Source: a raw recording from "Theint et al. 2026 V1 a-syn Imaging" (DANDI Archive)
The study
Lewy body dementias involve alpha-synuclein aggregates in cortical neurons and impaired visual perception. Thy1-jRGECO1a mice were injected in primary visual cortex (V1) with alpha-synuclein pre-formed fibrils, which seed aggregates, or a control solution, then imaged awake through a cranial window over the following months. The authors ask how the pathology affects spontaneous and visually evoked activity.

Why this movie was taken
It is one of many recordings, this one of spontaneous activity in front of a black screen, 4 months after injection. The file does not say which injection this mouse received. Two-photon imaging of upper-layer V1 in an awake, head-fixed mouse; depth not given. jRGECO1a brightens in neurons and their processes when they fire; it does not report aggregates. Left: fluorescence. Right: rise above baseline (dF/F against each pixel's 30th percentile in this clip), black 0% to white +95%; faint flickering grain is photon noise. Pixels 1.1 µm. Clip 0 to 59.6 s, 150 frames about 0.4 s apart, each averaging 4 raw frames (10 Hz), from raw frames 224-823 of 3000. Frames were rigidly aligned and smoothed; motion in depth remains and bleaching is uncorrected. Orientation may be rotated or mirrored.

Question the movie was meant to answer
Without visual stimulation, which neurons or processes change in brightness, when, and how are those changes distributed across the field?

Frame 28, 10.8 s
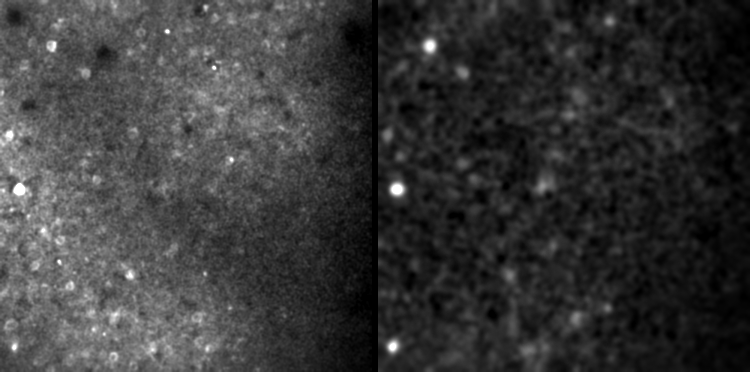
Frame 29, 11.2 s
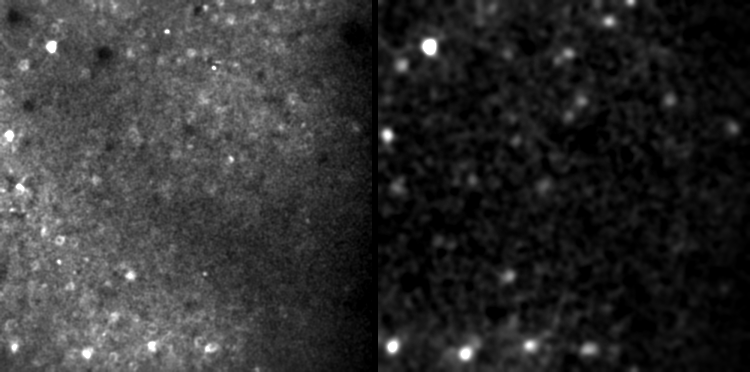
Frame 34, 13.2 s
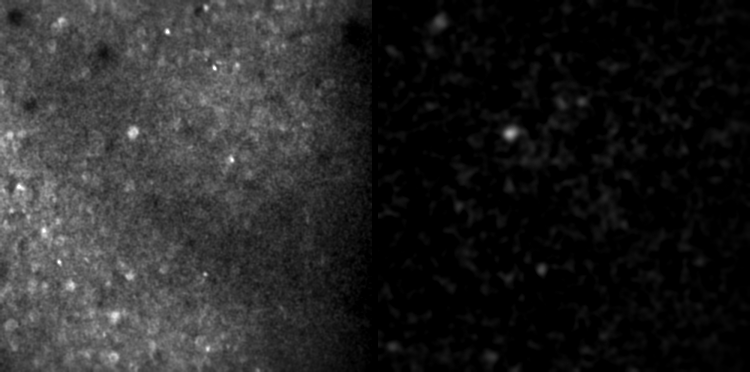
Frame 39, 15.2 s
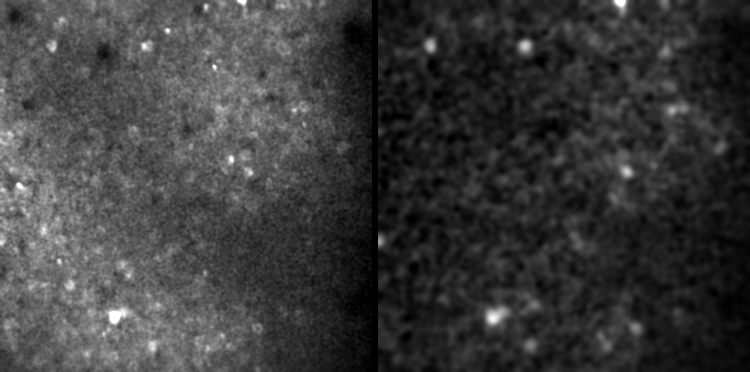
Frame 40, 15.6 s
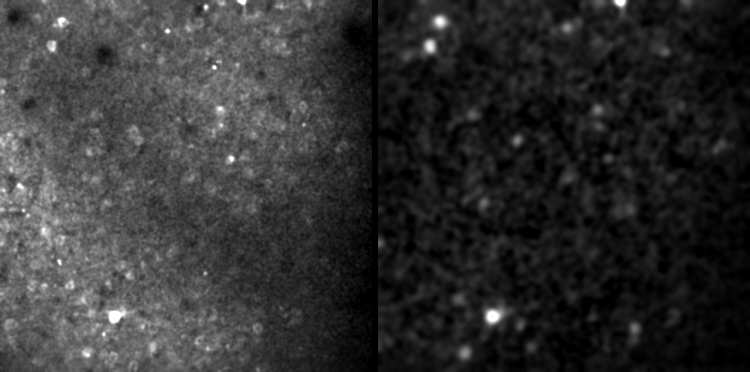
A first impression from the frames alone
Co-firing of a distant pair recurs at a repeated 2.8 s interval, in two runs of three. The pair's joint rises were recorded at 10.8, 13.6, 16.4, 26.8, 29.6, 32.4 and 38.0 s. The intervals are 2.8, 2.8, 10.4, 2.8, 2.8 and 5.6 s, so four of six are exactly seven frames and one is twice that. The notes reported the pairing but not this spacing. A slow common drive (network or arousal rhythm near 0.36 Hz) that comes in bouts could gate both cells. Breathing- or movement-related depth motion aliased by 0.4 s sampling is another explanation. The regularity was found after the fact on a coarse time grid, and the 29.6 s event is weak in both members, because the upper-left cell's neighbour was the brighter one then.

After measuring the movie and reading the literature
Scattered neurons fire together at similar intervals
In one minute of mouse visual cortex activity, two neurons a third of a millimetre apart lit up in the same 0.4 s frame six times, a third cell joined all six, and three of the five gaps were about 2.8 seconds; the shared firing is solid, but one minute cannot show whether the spacing is a true rhythm.

The decisive test of a rhythm, the other 240 s with behaviour, cannot be run on this clip. What can be tested is one minute.

Two neurons in upper V1, 333 µm apart, rose in the same frame in 6 of the 7 reported events. Their correlation, 0.79, is the highest of 11,616 distant pairs. None of 300 surrogates produced a best pair that strong, and removing motion and field brightness leaves 0.73. The flashes are confined to somata and do not follow sharpness. It falls to 0.59 without the largest event and 0.30 in the last 20 s.

The list belongs to the lower-left cell. At 16.4 s the upper-left cell is already falling; at 29.6 s, the doubted event, both truly rise. So three of five joint intervals are 2.8 s, not four of six. The upper-left cell fires additional times and is not regular.

The pair is not exclusive. A third ring-shaped soma has onsets at 7 of 7 events; no shifted list gave any of 154 sites more than 4. A diffuse patch matches 5 of 7. But the third soma fired three more times alone, two of those seven frames apart, and its correlation with the upper-left cell is modest, 0.37. This is a scattered, imperfect ensemble.

Its cause is untested. Field brightness and activity elsewhere rise on average, but clearly at only 3 of 7 events; motion effects are mixed and uncorrected. Movement or arousal, as described in head-fixed mice (PMC11136495), is a candidate, about even odds. The nearest known result is spontaneous V1 ensembles (PMC8376248); only the spacing would be new.

Is the spacing a rhythm? For the lower-left cell p is 0.0003-0.014 for onsets, 0.053 for peaks in the window; for the corrected joint list 0.005-0.07. The long gap, 26 frames, breaks a strict clock. Seven-frame intervals exceed chance field-wide, but not once four sites are removed and all lags considered (p 0.18), and the population component is absent in the first third. Field brightness has the same lag (p 0.007), including over dark vessels, so gain or scattered light may contribute. None of 4 testable other movies shows it, though the method recovers the 4 s grating cycle. Averaging cannot create the co-firing, but it rounds intervals to 0.4 s.

Seen: co-firing of three somata in six events, and clustered intervals, in one movie of one mouse. Undecided: transient rhythm, about 35%, against a lucky run, about 55%. The source paper could not be opened and the injection is unknown.

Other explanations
1. Chance spacing chosen after the fact (about 55% for the spacing). For: six joint events, p 0.04-0.07 with refractory period or tolerance; 0 of 4 other movies; 26-frame gap; rest of field p = 0.18; UL not regular. Against: LL and the third soma are the two most regular of 24 testable sites and the field median has lag-7 p = 0.007; but these share the same events and are not independent.

2. Depth motion or aliased breathing (about 5% for the flashes; about 10% as a contributor to timing). For: motion terms explain 27% of LL variance; blur and x-shift effects at events. Against: sharpness r is 0.03 (UL) and 0.05 (LL); flashes to +140% while one close neighbour has r = -0.16 and the other 0.32; pair r is 0.74 after motion removal; lag-7 of x shift, y shift and blur is weak (0.06-0.09, p 0.12-0.20; 0.11 for blur and -0.17 for speed in another version).

3. Illumination, detector gain or scattered neuropil light: the roughly 4% field flicker has lag-7 values of 0.16-0.26 even over vessels and the dark corner, so part of the population rhythm may be this. It cannot make 30-140% flashes in chosen somata (under 3%).

4. Neighbour bleed-through at 29.6 s: rejected.

5. Direct coupling of the pair, or alpha-synuclein effect: untested; injection unknown.

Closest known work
Nearest: PMC8376248 (passages opened), coactive two-photon ensembles in awake mouse V1 in spontaneous activity. Same: small coactive groups without changing stimulus. Different: GCaMP6, stability over weeks. Left as new: only the repeated 2.8 s spacing in one clip, unproven; I did not see it in the passages read.
PMC11136495 (passages opened): scattered cortical neurons aligned with walking, whisking, twitching and pupil-oscillation epochs in head-fixed mice, with rhythmic wheel balancing. A candidate mechanism; behaviour was recorded there, not here.
PMC8643497 (passages opened): alpha-synuclein fibril mice, somatosensory cortex; pairwise correlation raised during whisking, not when stationary. Different area, indicator and question.
PMC9816213 (passages opened): respiration-entrained units at 1-14 Hz, faster than 0.36 Hz.
Other abstracts: not opened; none seen to match.

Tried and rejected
Strict 2.8 s clock: rejected, the long gap is 26 frames. UL as a periodic cell: rejected. Neighbour contamination: rejected. One large event, or motion and brightness, driving the correlation: r stays 0.59 and 0.73. The third soma as a constant partner of the pair: rejected, 3 of its 10 events are alone. Excerpting and averaging: four-frame averaging cannot create same-frame flashes in separate somata, but the 0.4 s grid rounds intervals, so '2.8 s' means roughly 2.4-3.2 s and onset order below 0.4 s is lost; the 60 s excerpt (one fifth of the recording) is what leaves the rhythm undecidable; aliasing at the original 10 Hz is not excluded. There is no depth projection. Checks stopped on a library error, rerun as; a check was refused (search limit).

